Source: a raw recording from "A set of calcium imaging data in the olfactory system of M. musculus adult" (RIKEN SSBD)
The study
In vivo two-photon GCaMP imaging of the adult mouse olfactory system, from sensory neurons and their axon terminals to mitral/tufted cells. Activity is compared during nasal airflow (natural breathing, artificial sniffing or continuous flow) and during odors at several dilutions.

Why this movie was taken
It is one trial of a series pairing benzaldehyde or valeraldehyde with periodic or continuous airflow, and was not chosen for what it shows. Here the labels imply valeraldehyde 1:100 with continuous airflow in place of sniff pulses; the odor itself may be pulsed. The target is mitral/tufted cells, inferred to be dendrites in glomeruli; the GCaMP variant is not recorded. Both panels show the same 509 x 24 µm strip (0.66 µm per pixel, enlarged 3x). Top: fluorescence in gray, lightly smoothed. Bottom: dF/F against the 47-52 s mean, with 4 µm blur: black no change, red +30%, yellow +80%, white +150% or more, blue -25%, cyan -50%. The 207 frames, 0.106 s apart, each average 3 scans and cover 47.0-68.8 s of a 76 s recording. Odor onset is not recorded; about 54 s is inferred from other trials in the series. Motion and bleaching are uncorrected, and detector offset is not subtracted.

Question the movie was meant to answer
Does fluorescence in the strip change around the odor period under continuous airflow, and if so where, when and in which direction?

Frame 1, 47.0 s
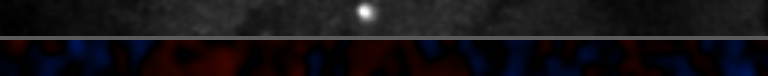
Mitral and tufted cells are the output neurons of the olfactory bulb. Each sends an apical dendrite into a glomerulus, where its tuft receives glutamate from sensory axons that share one odorant receptor, while local interneurons inhibit both partners. GCaMP reports calcium entering these dendrites through synaptic receptors and voltage-gated channels, so it follows excitation well and inhibition only as a drop from ongoing activity.

Sniffing normally packages this input into bursts, and in other work sensory neurons also respond to airflow pressure itself. Continuous flow probably removes that rhythm, so the trial asks how the dendrites respond to valeraldehyde, probably from about 54 s, without sniff-timed drive.

At present the dendrites appear to be at rest or at low tonic activity. Faint, diffuse neuropil fills the strip, somewhat brighter in broad stretches that could be glomeruli; glomeruli are often 50-100 µm wide, so the strip could slice through several. Small rises and falls in dF/F are interspersed along it, as expected from noise and weak spontaneous activity. One compact bright body, roughly 10 µm across, could be a cell body or a brightly labelled process. Its brightness does not mean it is active, because it shows no matching strong dF/F rise.

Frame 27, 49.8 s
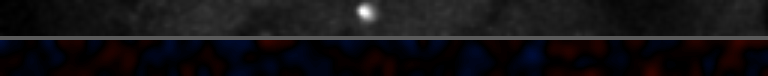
The mitral/tufted dendrites stay at baseline through these 2.8 s, with no calcium event that holds its place. Averaged over a glomerulus-sized stretch, fluorescence wanders by only a few percent, and the weak rises and falls reshuffle within about half a second. Even the stretch of brighter neuropil that read slightly high at 47.0 s is mixed by 48.4 s and slightly low in parts by 49.3 s. A shared dendritic burst should instead fill one tuft together, with sharp borders.

No rhythm appears either, and this is a real absence. In trials of the same series with one artificial sniff per 0.6 s, the same stretches of tissue swing by roughly 7-47% at every sniff before any odor; here any 0.6 s rhythm is about 1% or less. In other work airflow alone excites sensory axons in about half of glomeruli [PMC13116878]. Continuous flow has therefore removed the sniff-timed drive to these tufts. Steady, unpatterned firing would still be invisible, since dF/F is measured against this same period. The compact bright body keeps its position and brightness, so the tissue is stable.

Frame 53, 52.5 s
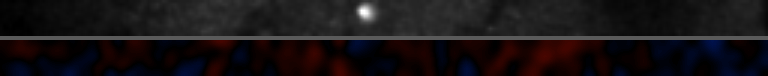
The mitral/tufted dendrites are still at baseline just before the inferred odor onset, with no sustained calcium response. The nearest thing to an event is a weak rise at 50.2 s in the neuropil beside the bright body. It spans roughly 60 µm, about the width of a glomerulus, but stays well under +30% and is almost gone by 50.7 s. The same neuropil then reads slightly low at 51.6-52.1 s and slightly high again at 52.5 s, so I read this as noise. A brief spontaneous burst shared within one tuft remains possible, since external tufted cells burst without odor in other work.

At 52.5 s another weak, glomerulus-sized rise lies on the far side of the bright body. Only if it persists or grows would it suggest that a tuft is being recruited. The bright body stays steady, which argues against large tissue movement.

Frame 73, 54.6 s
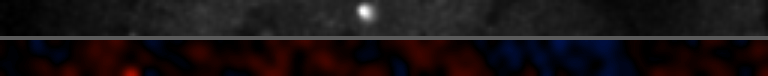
The mitral/tufted dendrites show no sustained calcium response by 54.6 s, shortly after the inferred odor onset. The rise flagged at 52.5 s did not persist: it faded by 52.8 s and gave way to slightly low values by 53.2 s. It then recurred in the same neuropil at 53.5-53.7 s, about 70 µm wide and averaging only about +7%, and flickered back to a similar level at 54.0 s before the stretch turned slightly low at 54.6 s.

These flickers exceed the usual noise of that stretch and repeat in one place, which would fit brief, spontaneous bursts shared by one glomerulus's tufts. Nothing comparable precedes the odor there in a second valeraldehyde trial, so I do not count them as odor recruitment; noise or slight tissue movement also remains possible.

At 54.6 s, a focal rise of roughly 10 µm, about +20%, appears at the strip's edge, away from that neuropil. A faint speck accompanies it, so a process moving into view is as plausible as local calcium entry. If odor has reached the nose, it has not yet produced a detectable, lasting response.

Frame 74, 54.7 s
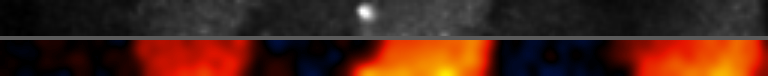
Mitral/tufted dendrites in three separate glomeruli are now strongly excited, and calcium rises in all three within one 0.1 s frame. The responding patches are about 70-90 µm wide, the far-end one cut by the end of the strip. Each spans the strip's full 24 µm width with fairly sharp borders, as expected when tufts sharing one glomerulus receive common receptor input. The patch beside the bright body reaches roughly +50%, the one near the far end about +40%, and the third about +25%. GCaMP brightening is also visible in the raw fluorescence, while the neuropil between stays near baseline, which argues against movement or an illumination change.

The near-simultaneous start suggests a shared volley from sensory neurons as valeraldehyde reaches the nose. A pressure transient or a breath is unlikely to be the whole cause. A second valeraldehyde trial excites the same three glomeruli within 0.1 s of the same moment, whereas benzaldehyde under the same continuous flow excites a broader set then. Differing strengths may reflect receptor affinity, but resting brightness also affects dF/F.

The bright body shows no comparable rise. The focal spot seen at 54.6 s has faded, so it probably did not seed this response.

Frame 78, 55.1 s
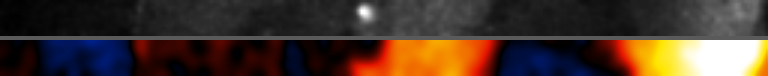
The three glomeruli share an onset but not a time course, so the tufts' first burst is now being shaped differently in each. All strengthen sharply by 54.8 s. The weakest reaches about +75%, then falls almost to baseline by 55.1 s. The one beside the bright body approaches +150% through 54.9 s and drops to roughly +55%, while the far-end tufts are still above +150% in their brightest part.

A brief shared volley would explain the common start. Local inhibition, presynaptic suppression or receptor adaptation could cut the weakest response short. The far-end response may outlast the others because its input is longer, or simply because its calcium has further to fall from a higher peak.

The neighbouring tissue splits. The stretch between the weakest glomerulus and the bright body rises briefly to about +10% at 55.0 s, then loses it by 55.1 s, so its tufts may get a weak, short excitation, although scattered light from bright neighbours could add to it. Two other stretches dip by roughly 4-7%: the outer flank, sharply bounded and about 60 µm wide, and the stretch between the two stronger glomeruli. Lateral inhibition of tonically active tufts is plausible, though not yet proven.

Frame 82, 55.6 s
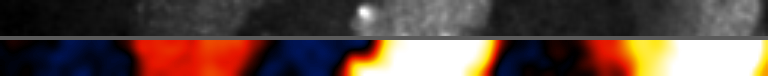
A second excitatory volley now reaches the same three glomeruli, so their mitral/tufted dendrites are firing in bursts rather than holding one response. All three fall to a trough at 55.3 s, turn upward together at 55.4 s and peak at about 55.6 s, some 0.6 s after the first peak. That is the interval of the artificial sniffs used elsewhere in this series. In three other continuous-flow trials the second peak comes within about 0.1 s of the same recording time, and no such rhythm precedes the odor. An external clock, most likely pulsed odor, therefore explains the repeat better than free breathing or tuft bursting. The far-end tufts also dipped, to about +80%, so their drive is intermittent too.

The balance has shifted. The tufts beside the bright body rebound from about +20% to above +150%, exceeding their first peak, while the weakest glomerulus regains only about +30%. Its tufts dipped below baseline between bursts, which suggests a loss of tonic activity, through local interneurons or a lapse of receptor input. The neuropil between these two glomeruli stays about 5-6% low as both brighten, consistent with lateral inhibition.

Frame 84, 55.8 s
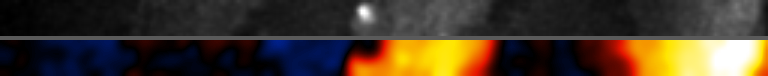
The second burst is ending in all three glomeruli, with calcium falling as the shared drive wanes, but at unequal rates. The weakest glomerulus's tufts drop from about +30% to baseline within 0.2 s. Those beside the bright body fall from above +150% to roughly +70%, and the far-end tufts keep a shrinking core above +150%.

If indicator decay alone set the fall, all three should lose a similar fraction. The weak glomerulus loses essentially everything, so its input probably stops between volleys or is offset by inhibition. The far-end tufts lose the smallest fraction. Their receptor input may last longer into the gap, or their calcium may clear more slowly from a larger load; continued drive is not required. Saturation of the map hides how far the strongest core has dropped.

The stretch between the weakest glomerulus and the one beside the bright body stays about 6-7% low even as both dim. That suggests a lasting suppression of tonic activity rather than inhibition locked to each burst, although slow bleaching or drift could contribute. The dip between the two stronger glomeruli is patchier and close to baseline.

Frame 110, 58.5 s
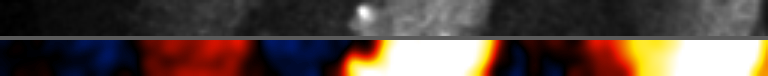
The mitral/tufted dendrites are now paced by a regular train of volleys. After the second burst come five more, peaking near 56.2, 56.8, 57.4, 58.0 and 58.5 s, so the period is 0.6 s with no missed beat. All three glomeruli rise and fall together; the far-end peak trails by at most about 0.05 s. The timing recurs, within about 0.1 s, in a repeat trial and in benzaldehyde trials under the same flow. Odor pulses are therefore the likely pacemaker, since free breathing would not stay locked to the recording.

The tufts beside the bright body swing between about +30-50% and above +150%, and the far-end tufts between about +70-100% and above +150%. Part of each floor is calcium that has not cleared before the next pulse. The weakest glomerulus falters: its peaks decline from about +24% to +16%, and it falls to or slightly below baseline between pulses. Receptor adaptation, presynaptic suppression or growing inhibition could explain that.

The outer flank dips by about 5-7% just after each burst and returns to near baseline in each trough, about 0.1 s behind the active glomeruli. Burst-locked lateral inhibition would do this. The stretch between the weakest glomerulus and the one beside the bright body stays low without such a rhythm.

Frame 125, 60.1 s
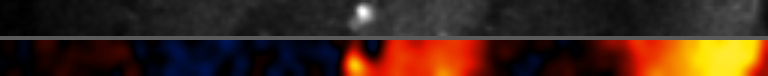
The 0.6 s train continues without a break, with troughs at 58.9, 59.5 and 60.1 s and bursts at about 59.2 and 59.7 s between them. The tufts beside the bright body fall to about +45%, +33% and +35% and regain at least +145% in both bursts. The far-end tufts dip less, to roughly +70-85%, because they start from a higher peak or clear calcium more slowly. The strong glomeruli thus follow each presumed odor pulse with little sign of fatigue.

The weakest glomerulus drops about 3-9% below baseline in each trough and rebounds only to about +12-14%. Weakening receptor input or growing inhibition could explain its fading.

The outer flank again mirrors the bursts, falling to about -4 to -5% just after each and lifting to between 0 and +4% in the troughs. That suits burst-linked lateral inhibition. In other work such inhibition reaches output neurons from only a few scattered glomeruli [PMC6367436], which could explain why other stretches lack the rhythm.

The bright body has drifted by well under 1 µm, too little to cause these wide, rhythmic swings. A compact process touching it keeps brightening from burst to burst and holds its calcium through the troughs, unlike the tufts around it.

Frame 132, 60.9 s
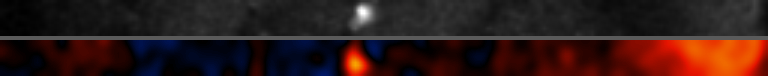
The shared volley returns once more, and then the train stops. All three glomeruli rebound to a peak near 60.4 s, the tenth burst: both stronger ones exceed +150% in their brightest parts, while the weakest gains only about +11%. The next burst, due at about 60.9-61.0 s, has not begun. The tufts beside the bright body instead fall steadily to roughly +40% at 60.7 s and near baseline at 60.9 s, the first full return there since the response began. Early in this fall they follow the same course as after earlier bursts, now uninterrupted, so the partial troughs needed no tonic odor drive; the presumed odor pulses have probably ended.

The far-end tufts still hold about +35% on average. They also fell more slowly after earlier bursts, so slower calcium clearance or a higher peak may suffice. The weakest glomerulus is again slightly below baseline, consistent with lingering inhibition.

A spot of roughly 10 µm touching the bright body stays near +50-60% while its neighbouring tufts go quiet. In the raw fluorescence it is a distinct lobe absent before odor, so it is probably a separate process or small cell that accumulated calcium over the bursts. The tissue has also shifted by about 0.5-1 µm, which explains a small dip on the body's other side.

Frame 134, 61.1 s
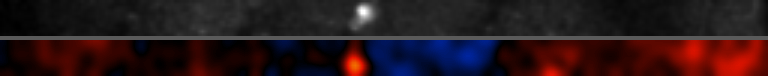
The tufts beside the bright body now go past recovery into suppression. Their calcium falls below the pre-odor level by 61.0 s and reaches about -9% at 61.1 s. The dip fills that glomerulus, about 85 µm wide, and ends at a fairly sharp border, so it probably belongs to its tufts. Lapsing odor drive alone should return them only to baseline. An undershoot suggests that tonic activity has also been cut, by inhibition recruited by the preceding bursts, by the cells' own afterhyperpolarization, or by adapted receptor neurons. In other work, suppressed mitral/tufted calcium nearly always came with reduced glutamate input [PMC8059884], which favours a loss of drive over direct inhibition.

The neighbourhood swings the opposite way. The outer flank and the stretch toward the far-end tufts, both low or flat during the bursts, now sit about +7-8% above baseline, as release from inhibition would produce. The weakest glomerulus and the stretch between it and the bright body recover close to baseline, so bleaching cannot explain the new dip. The far-end tufts decline from about +35% to +16%, with no new volley.

The lobe touching the bright body keeps its calcium, near +45% at its peak, so it is slower to clear than the tufts.

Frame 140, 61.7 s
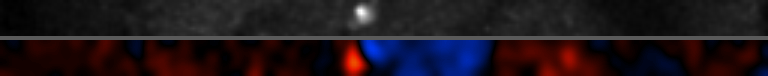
The mitral/tufted dendrites have entered a quiet post-response state, with suppression confined to one glomerulus. The tufts beside the bright body hold at about -9 to -12% throughout, with the same width and sharp far border, so this is a sustained loss of tonic activity rather than a pause between volleys. The far-end tufts fade from about +16% to near baseline by 61.7 s, fastest at first, as expected when drive has ended and calcium clears.

These far-end tufts have not undershot yet, although they fired at least as strongly. Burst size alone therefore does not explain the dip; glomerulus-specific inhibition, receptor adaptation or higher resting activity probably does.

The outer flank stays about +4-7% and the stretch toward the far-end tufts about +6-12%, so release from inhibition is already under way in two neighbours while the suppressed tufts remain low. No volley has come since the burst near 60.4 s, so two 0.6 s beats have now been missed.

The tissue sits about 1 µm from its pre-odor position, toward the lobe. That explains the deeper dip on the body's opposite edge, but not the uniform dip across the glomerulus. Nor does it create the lobe's signal, since a benzaldehyde trial with the same shift has no lingering lobe.

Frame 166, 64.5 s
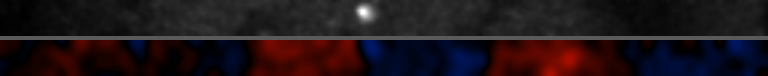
The circuit is moving from suppression into rebound: tufts on both sides of the quiet glomerulus now read above their pre-odor level. The stretch toward the far-end tufts, already raised at 61 s, strengthens to about +10-19% through 62-64 s, with small brighter foci. The stretch toward the weakest glomerulus, low during odor, lifts from about 62 s, wavers, then fills to about +10% by 64.0-64.5 s. Each is roughly 60-70 µm wide with fairly sharp edges, so both are probably glomeruli in their own right. A second valeraldehyde trial repeats both rises in the same places and order. Release from inhibition, post-inhibitory rebound or an off-response of their receptor neurons could drive this slow change, which lacks the earlier volleys.

The suppressed tufts recover most of the way, from about -12% to roughly -2 to -4%, patchily, so their inhibition or receptor adaptation is easing. The far-end tufts now read about 3-4% low, so a mild undershoot there may only have been delayed.

The lobe touching the bright body fades toward its surroundings over about 2 s, as slow calcium clearance would do. The tissue stays displaced by about 0.7 µm, too little to produce rises this wide by in-plane movement, although a shift in depth is not excluded.

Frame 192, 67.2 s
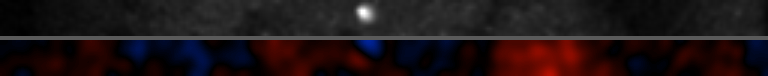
The suppressed tufts beside the bright body have recovered to about baseline, while rebound is splitting between their two neighbours. In those tufts, the uniform dip breaks up by 64.9-65.4 s. Values then wander from slightly low at 66.3 s to slightly high at 66.8 s, as expected if inhibition or receptor adaptation has mostly worn off.

The neighbour toward the weakest glomerulus wanes unevenly, from about +10% to roughly +3% at 66.8 s and +6% at 67.2 s. The opposite one peaks near +18% at 64.7 s, softens to about +6-9% around 65.1-65.9 s, then returns to about +13%. Unequal persistence suits glomerulus-specific tonic drive better than one shared release from inhibition. No volley accompanies it.

The far-end tufts stay mildly low, about -3 to -5%, apart from a brief return to baseline near 66.1 s, and reach it again at 67.1-67.2 s, supporting a delayed undershoot there. The weakest glomerulus fluctuates, often slightly low.

The lobe at the bright body has nearly cleared, to about +7-12%. The small dip on the body's opposite edge persists, and the tissue remains about 0.3-0.7 µm from its pre-odor position, so a small depth shift could still contribute to these slow rises.

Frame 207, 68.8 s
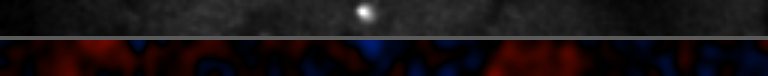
The mitral/tufted dendrites are settling back toward their pre-odor state, with one clear after-effect. The neighbour on the far-end side of the formerly suppressed tufts drops from about +13% to roughly +8% by 67.5 s, then holds near +6-9% to 68.8 s across the same glomerulus-sized stretch. Its tufts probably keep some raised tonic activity, from lasting receptor drive or reduced inhibition, though a small depth shift cannot be excluded. The neighbour toward the weakest glomerulus flickers between baseline and about +5% and is mixed at the end, so its rebound has nearly run out.

The formerly suppressed tufts and the far-end tufts now waver around baseline, supporting reversible inhibition or adaptation. The weakest glomerulus is patchily low until 68.6 s, but not convincingly suppressed.

No volley returns, so within this trial the ten strong bursts stay confined to the inferred odor period, with the last of their calcium clearing by about 61.5 s. Continuous airflow alone evokes no rhythm before or after odor, whereas sniff pulses do so in periodic-flow trials of the same tissue. Steady airflow-driven firing would still be hidden in the baseline.

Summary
Mitral/tufted dendrites gather receptor input within each glomerulus, while local interneurons shape their firing. From 47.0 to 54.6 s the presumed tufts showed only weak, transient fluctuations and no rhythm. At 54.7 s calcium rose together in three glomerulus-sized patches. Ten bursts followed at a steady 0.6 s period, the last peaking near 60.4 s, with all three patches in step to within about 0.05 s. The far-end tufts and those beside the bright body repeatedly exceeded +150% and fell only part-way between bursts, mainly because calcium had not cleared before the next one. The weakest glomerulus peaked near +75%, then faded to about +11% and fell to or below baseline between bursts. An outer flank dipped about 5-7% just after each burst, and another neighbour stayed low throughout.

The train then stopped. The tufts beside the bright body reached baseline at 60.9 s and about -9 to -12% by 61.1-61.7 s, while the far-end tufts decayed more slowly and dipped mildly later. One neighbour rose from about 60.6 s, to roughly +10-19% at 62-64 s, and another from about 62 s, to about +10%, consistent with release from inhibition or delayed drive. By 68.8 s most tufts were near baseline, with one neighbour still about +6%.

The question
Answered for this strip. Fluorescence clearly changes around the inferred odor period: three separate patches rise from 54.7 s and burst every 0.6 s until about 60.4 s, clearing by about 61.5 s (54.7 and 58.5 s frames). Decreases are weaker: one flank dips with each burst and one stretch stays low (58.5 s), and the patch beside the bright body undershoots afterward (61.1 s). Late, modest rises occur in neighbouring stretches, one still present at 68.8 s. Sharp patch borders and unchanged neuropil between them make movement an unlikely cause of the main response; in-plane shift is only about 1 µm. A second valeraldehyde trial repeats the patches, timing, undershoot and late rises, and benzaldehyde under the same flow excites a different set, so an odor-specific response is likely. Continuous airflow abolishes the 0.6 s rhythm seen before odor in periodic-flow trials. Without a blank, odor timing or a breathing record, the link to valeraldehyde and to odor pulses remains an inference.

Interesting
1. Bursts recur every 0.6 s despite continuous airflow, at nearly the same recording times in four continuous-flow trials, and only during odor. Pulsed odor is the likely clock; free breathing or network bursting would not stay so locked. I am confident of the rhythm and fairly sure of its external timing. Record the valve command and odor concentration at the nose, then repeat with steady odor.

2. The weakest glomerulus fades from about +75% to +11% across bursts, while the two others still exceed +150%; it fades in the repeat trial too. Receptor adaptation, presynaptic suppression or growing inhibition could act glomerulus by glomerulus. In other work, glutamate input to these dendrites also adapts or persists differently between glomeruli [PMC8059884]. I am sure of the divergence, not its cause. Image receptor terminals and dendrites together, across dilutions and with GABA-B receptors blocked.

3. A flank dips about 0.1 s behind each burst, and after the last burst one glomerulus undershoots while its neighbours rise. This could be lateral inhibition followed by release, receptor adaptation or an off-response. I am confident these small changes are reproducible, since a second trial shows them, with a shallower undershoot; their mechanism is unknown. Repeat with blank trials, motion-corrected volumetric imaging, a calcium-insensitive marker and interneuron silencing.

